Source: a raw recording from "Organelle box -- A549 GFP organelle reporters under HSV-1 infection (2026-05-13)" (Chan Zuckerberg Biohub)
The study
Live human A549 lung adenocarcinoma cells, each well carrying one GFP-tagged organelle marker, were left uninfected or infected with mCherry-tagged herpes simplex virus 1 (HSV-1) at MOI 3 and imaged by spinning-disk confocal every 3 h. The collection allows organelles and nuclei to be compared with and without infection.

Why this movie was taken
It is one of 9 uninfected control fields (well A2) for the marker GOLGA2 (Golgi apparatus); 16 infected fields (well B2) share the marker and fixed contrast. Four panels show one field: top left, GOLGA2-GFP, maximum projection that may not span the whole cell depth; top right, label-free phase reconstructed from brightfield, one plane; bottom left, the viral mCherry channel, one plane, with no virus added to this well; bottom right, Hoechst (DNA), one plane. There are 8 frames, at 0 to 21 h after virus was added to the infected wells; 0.352 µm per pixel. Fluorescence is reduced in size, with gamma 0.7, and the brightest parts can saturate. Bleaching, drift and focus are uncorrected. Cells can move, divide or detach unseen between frames, and fields of one well may overlap. The field was not chosen for what it shows and may be uneventful.

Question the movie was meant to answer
Without virus, what do the Golgi marker, cells and nuclei look like over 21 h, and does anything change?

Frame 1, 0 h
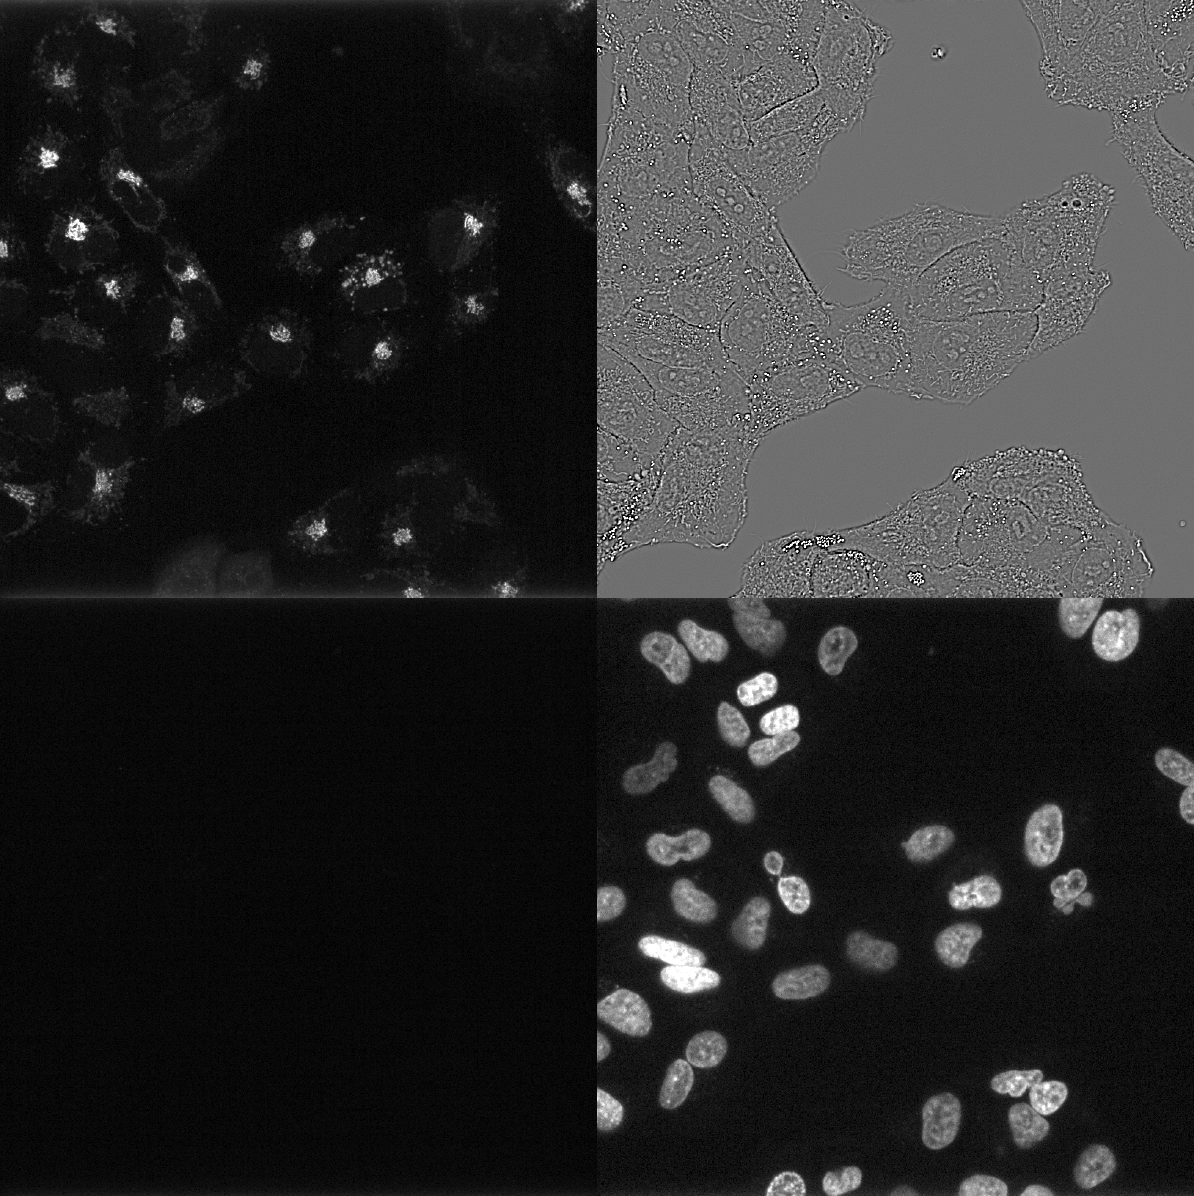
These A549 cells grow as epithelial islands with open substrate between them, and each cell keeps its secretory pathway organised around its nucleus. GOLGA2 (GM130) is a matrix protein of the cis-Golgi that helps tether incoming vesicles and link stacks. In other mammalian cells, dynein carries Golgi membranes along microtubules toward the centrosome, gathering them into a juxtanuclear ribbon that breaks up at mitosis and reforms afterwards. HSV-1 uses these membranes for envelopment and glycoprotein traffic, and is known to disperse the Golgi, so this virus-free well shows how much the organelle varies by itself.

At 0 h most cells with clear GOLGA2-GFP hold one compact cluster beside the nucleus, as expected of interphase. Expression varies: some cells are nearly dark, two at the lower edge have only a diffuse signal, and one in the central island has puncta scattered around its main cluster, so partial dispersal does not require virus. The cells are spread, with visible nucleoli and no obvious mitotic figures. Nuclei are mostly smooth ovals, but a few are dumbbell-shaped, and one is lobed with small satellite bodies, probably from an earlier faulty division, since its cell remains flat and attached. The viral channel is dark.

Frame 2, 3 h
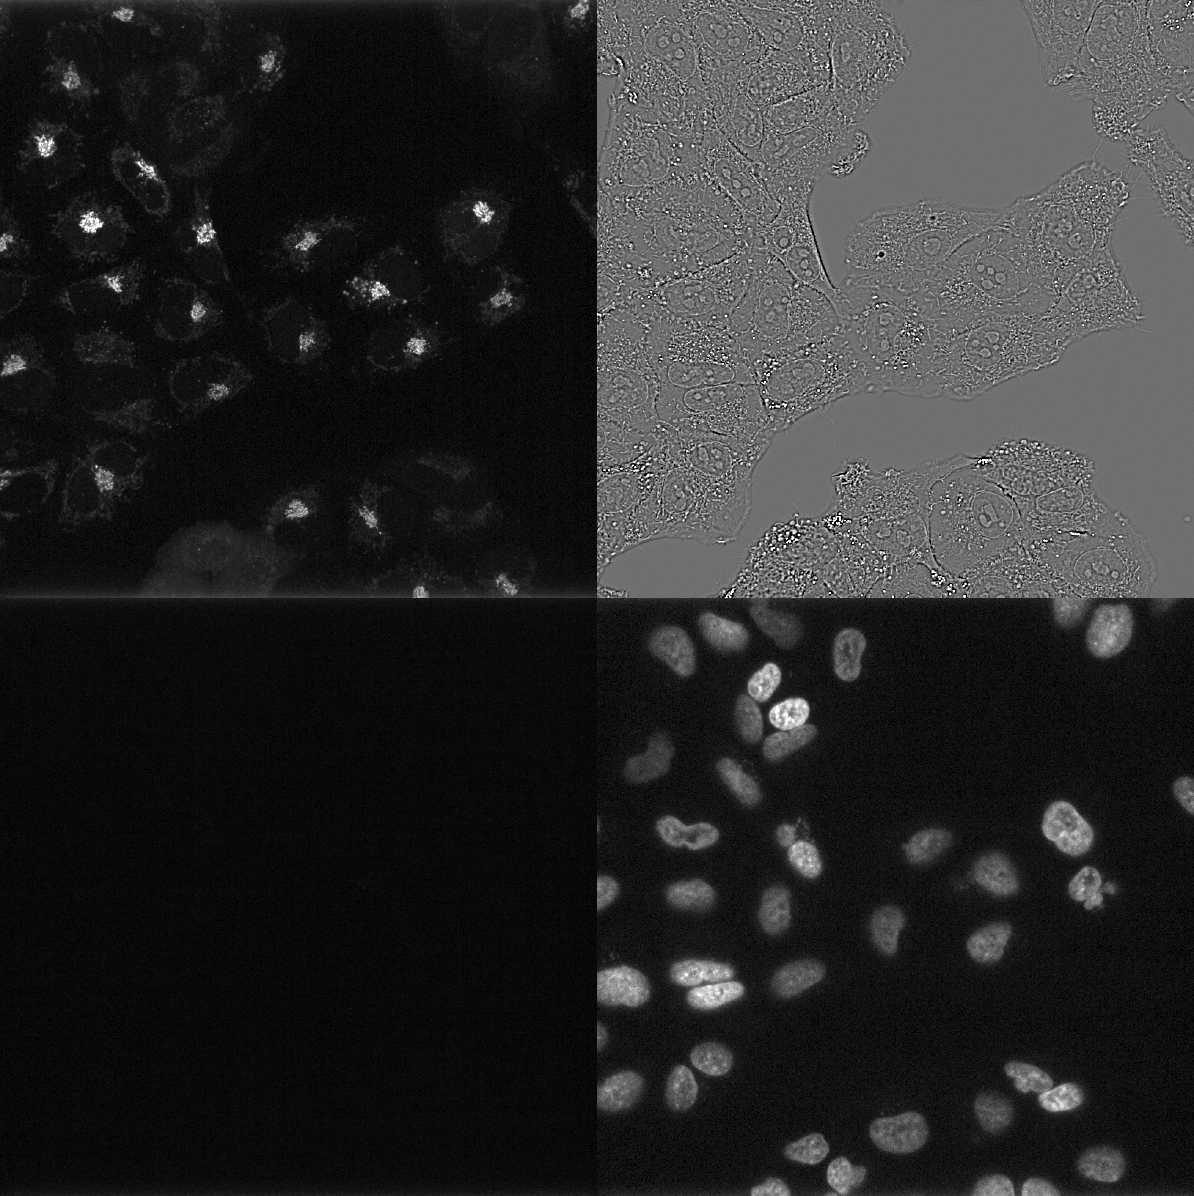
The uninfected cells keep their Golgi assembled while the islands crawl and rearrange. Most clusters move with their nuclei and stay compact, as expected if microtubule transport and matrix tethering keep regathering membrane as fast as it drifts. Around many clusters, faint GOLGA2 signal still extends into the cytoplasm, possibly transport carriers or a soluble pool.

The central-island cell with scattered puncta keeps them: roughly twenty separate puncta still surround its cluster, now mostly on one side, and its nucleus looks rounder and smoother. The scatter has been rearranged rather than cleared. That fits a lasting loose organisation at least as well as late post-mitotic reassembly; a 3 h gap cannot separate these. Diffuse signal at the lower edge persists without a clear cluster, probably mislocalised or overexpressed marker.

The cell with the lobed nucleus and satellite bodies remains attached, so the abnormality is tolerated so far. No mitotic figures appear. Hoechst is generally dimmer and softer, which could be focus or bleaching rather than chromatin change.

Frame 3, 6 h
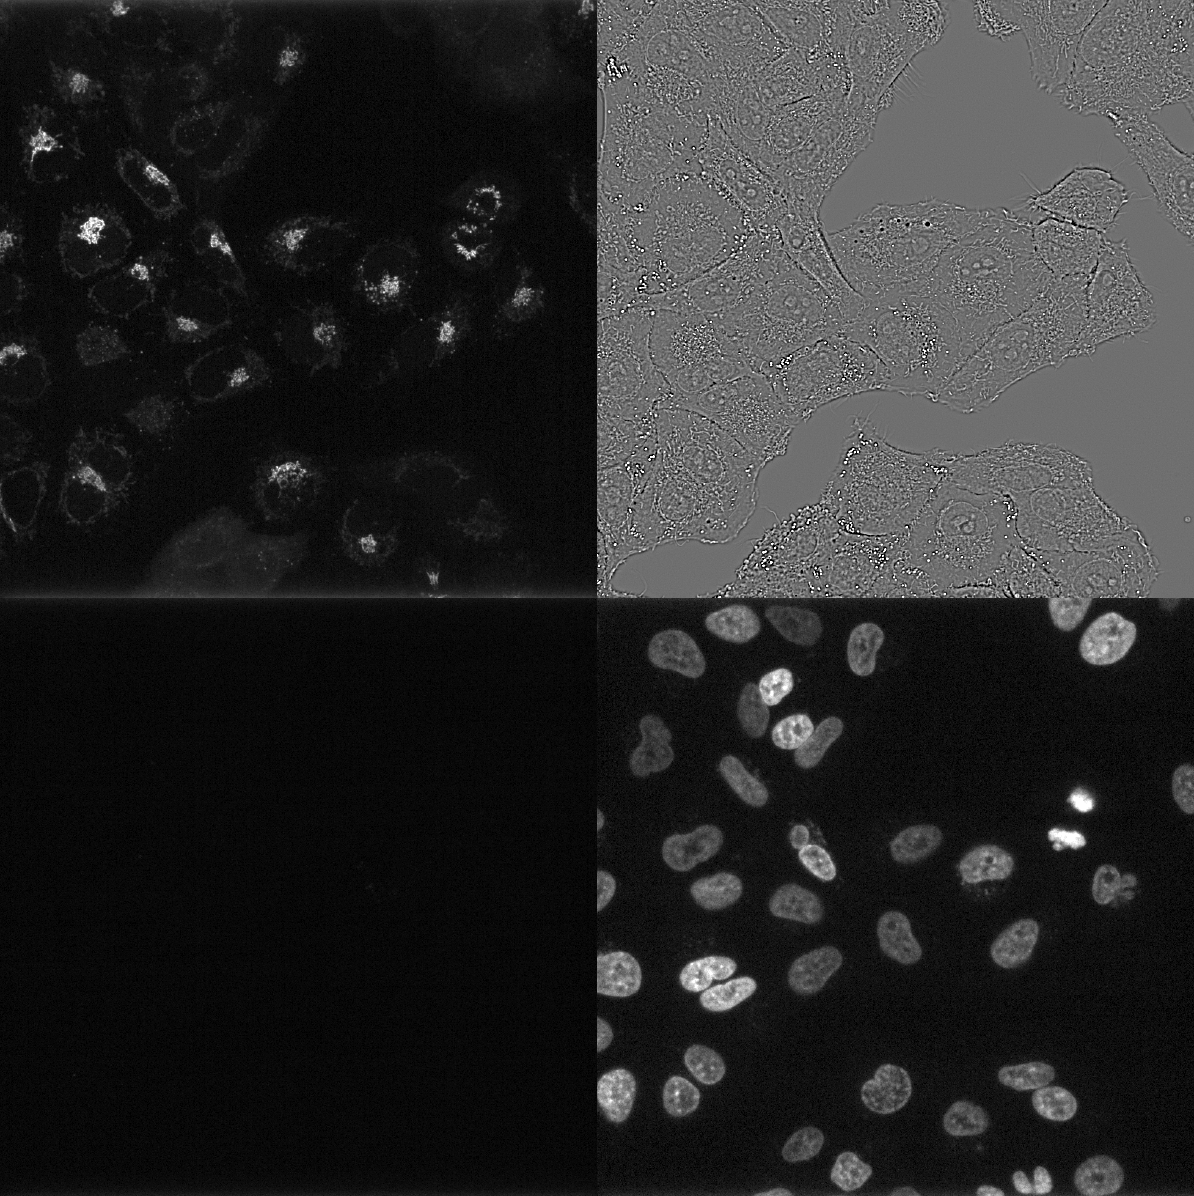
One cell at the free edge of the central island has divided, and its Golgi was partitioned and is now being rebuilt in both daughters. At 3 h it had one large, bright nucleus, consistent with replicated DNA, and a compact GOLGA2 cluster. Now two small, intensely Hoechst-bright chromatin masses lie in separate cells with a boundary between them, so this is probably late telophase or very early G1. GOLGA2 forms patches around each mass. In other mammalian cells, mitotic kinases phosphorylate GOLGA2 and block its tethering of vesicles; dephosphorylation then lets stacks and ribbon reform, which would explain this intermediate. Breakup itself fell between frames.

Most neighbours keep a juxtanuclear Golgi, but one cell in the lower island carries looser fragments over an indented nucleus whose chromatin has turned coarse and gathered at the rim. Together these suggest late G2 or early prophase, since in other mammalian cells the ribbon unlinks in G2, before mitosis (PMC9263219). The dumbbell nucleus at left has become bean-shaped, so that constriction was not fixed. Hoechst detail is sharper again but no brighter, so focus explains the softness at 3 h while the dimming is a lasting loss of dye signal. The cell with the lobed nucleus persists.

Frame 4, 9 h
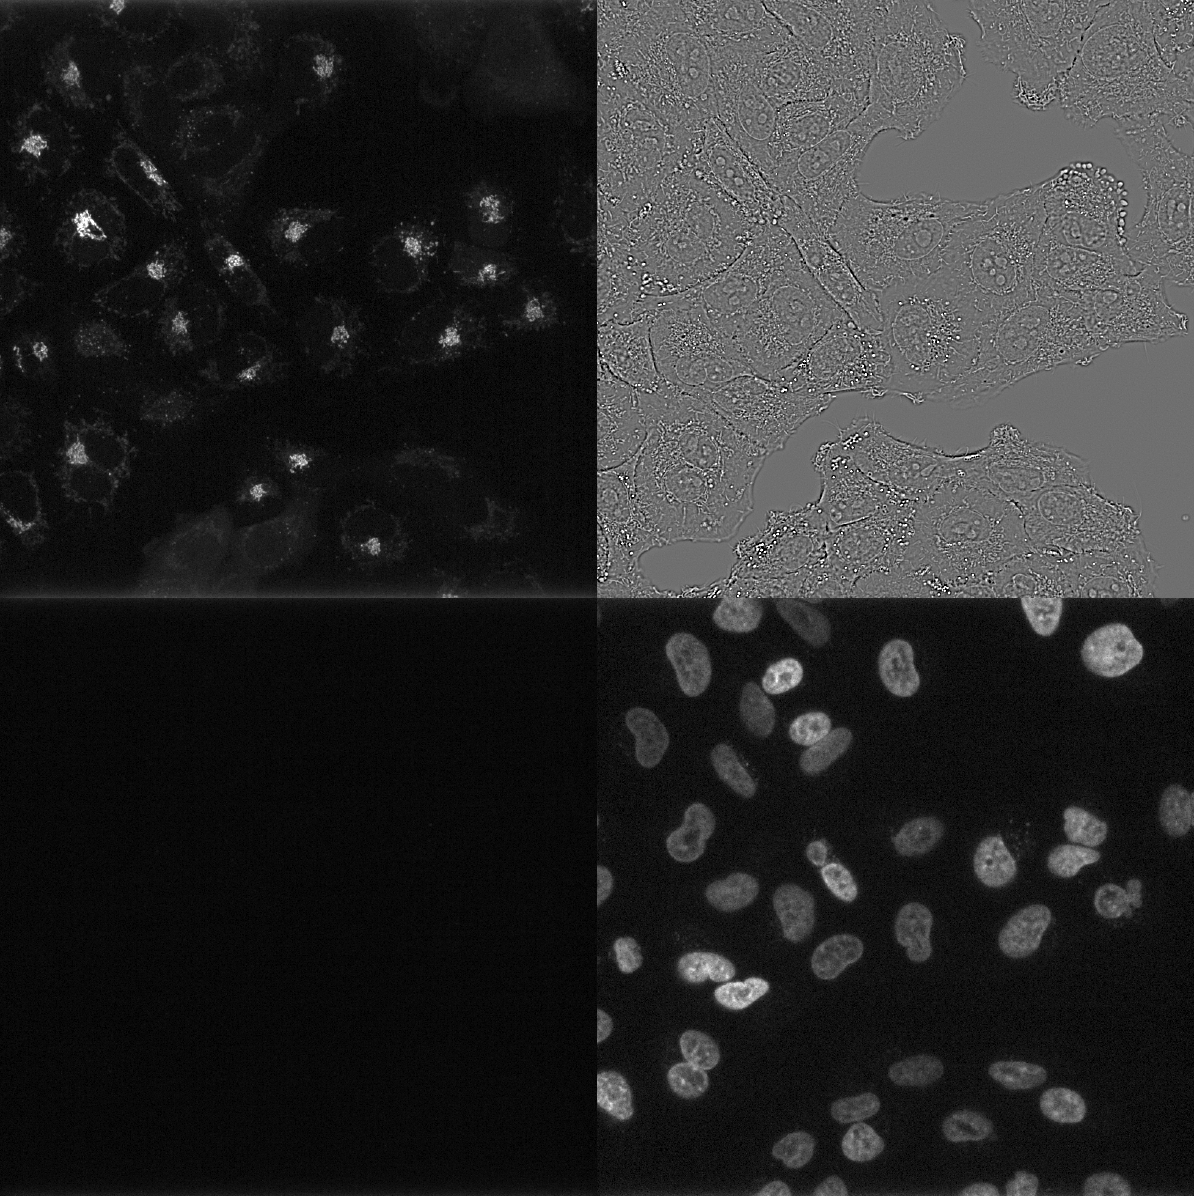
The daughters seen dividing at 6 h have finished returning to interphase. Their chromatin has decondensed into larger, dimmer nuclei, and the GOLGA2 patches have gathered into one compact cluster per cell, so Golgi reassembly here took no more than 3 h.

The lower-island cell with loose Golgi fragments appears to have divided unseen. Its large indented nucleus is replaced by two smaller ones, each with a tight GOLGA2 cluster. That supports reading the 6 h looseness as preparation for mitosis, and its Golgi too has gone from loosened to regathered in one interval. At the left margin, a large bright nucleus has also given way to a small one flanked by two clusters, possibly another division with the sister out of view.

In the central-island cell with scattered puncta, the main cluster has moved to the opposite side of the nucleus, and about as many puncta still surround it. Its loose Golgi has now lasted at least 9 h without division, so this is a stable interphase state rather than a passing one. Faint cytoplasmic Hoechst specks moved with it, suggesting that the whole pericentrosomal region shifted. The viral channel stays dark.

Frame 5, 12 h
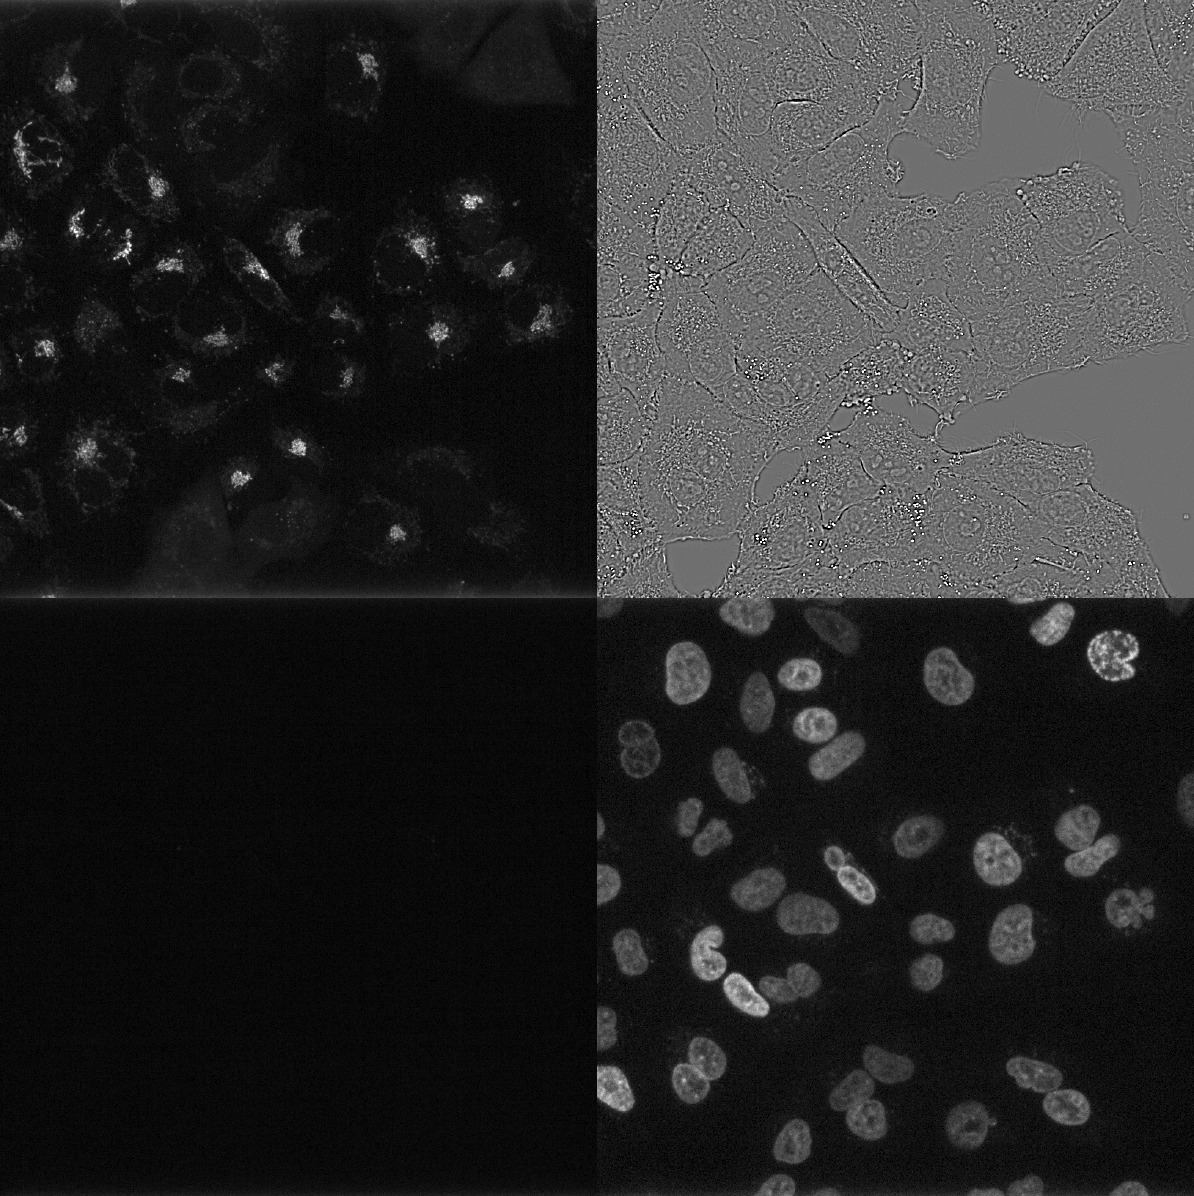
Proliferation has picked up in this uninfected population: at least three cells appear to have passed through mitosis since 9 h. The cell at left with a bean-shaped nucleus and large Golgi has become a pair with small, irregular nuclei and still-ragged GOLGA2 patches, so its Golgi is probably still reassembling. One pair in the central island already has small compact clusters, suggesting earlier division or faster gathering.

A second central-island mitosis looks faulty. Its two new nuclei lie pressed together beside a single GOLGA2 cluster, while the other Golgi share sits in a separate granular body where neither Hoechst nor phase shows a nucleus. The two nuclei hold about as much Hoechst signal as the parent nucleus did, so the furrow probably cut off a cytoplast and left both nuclei in one cell.

At upper right, a large nucleus has condensed into bright clumps around a notch while its cell stays flat, most likely prophase. Its GOLGA2-GFP is diffuse, so it cannot show how the Golgi breaks up.

Near the left margin, a compact Golgi has opened into strands around and across a two-lobed nucleus. Its chromatin has drawn into a bright rim around a dim interior, so late G2 or early prophase, with the ribbon unlinking, is likelier than simple deformation.

The central and lower islands have now made contact as cells crawl and multiply.

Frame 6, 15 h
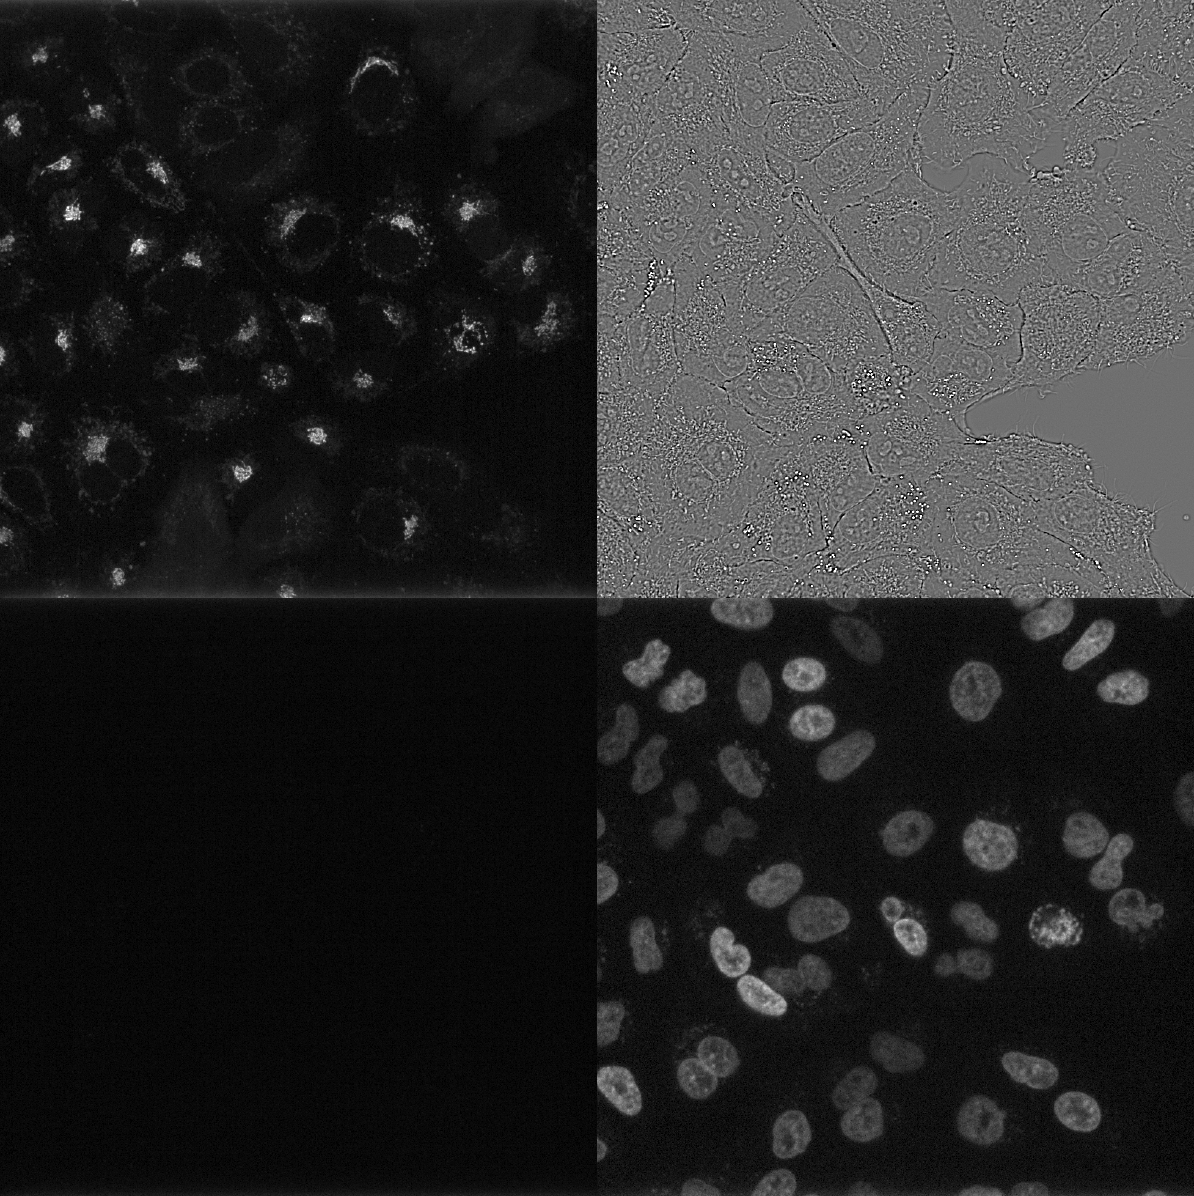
Mitosis now shows its effect on the Golgi directly: a cell near the edge of the central island has entered late prophase or prometaphase. Its chromatin has condensed into bright threads, and the GOLGA2 cluster that was compact at 12 h has broken into separate fragments around and over it, as expected when mitotic signalling unlinks the ribbon.

Other cells have completed this cycle. The upper-right prophase nucleus has given two daughters, and a large-nucleus cell at upper left has become a pair with lobed nuclei and small GOLGA2 clusters on their outer sides. The left pair with ragged patches now has compact clusters, again within 3 h. The stranded Golgi near the left margin has become two clusters beside two separated nuclei, so that cell most likely divided too.

The central-island cytoplast persists without a nucleus. Its GOLGA2 has loosened into separate spots, while the cell with two joined nuclei keeps one cluster. Golgi membrane can therefore survive without a nucleus for hours, but here it no longer gathers tightly.

A spindle-shaped cell has crawled forward, its nucleus advancing about 25 µm since 12 h, trailing a long process while its Golgi stays beside its nucleus. Spreading neighbours have closed most upper gaps. The viral channel remains dark.

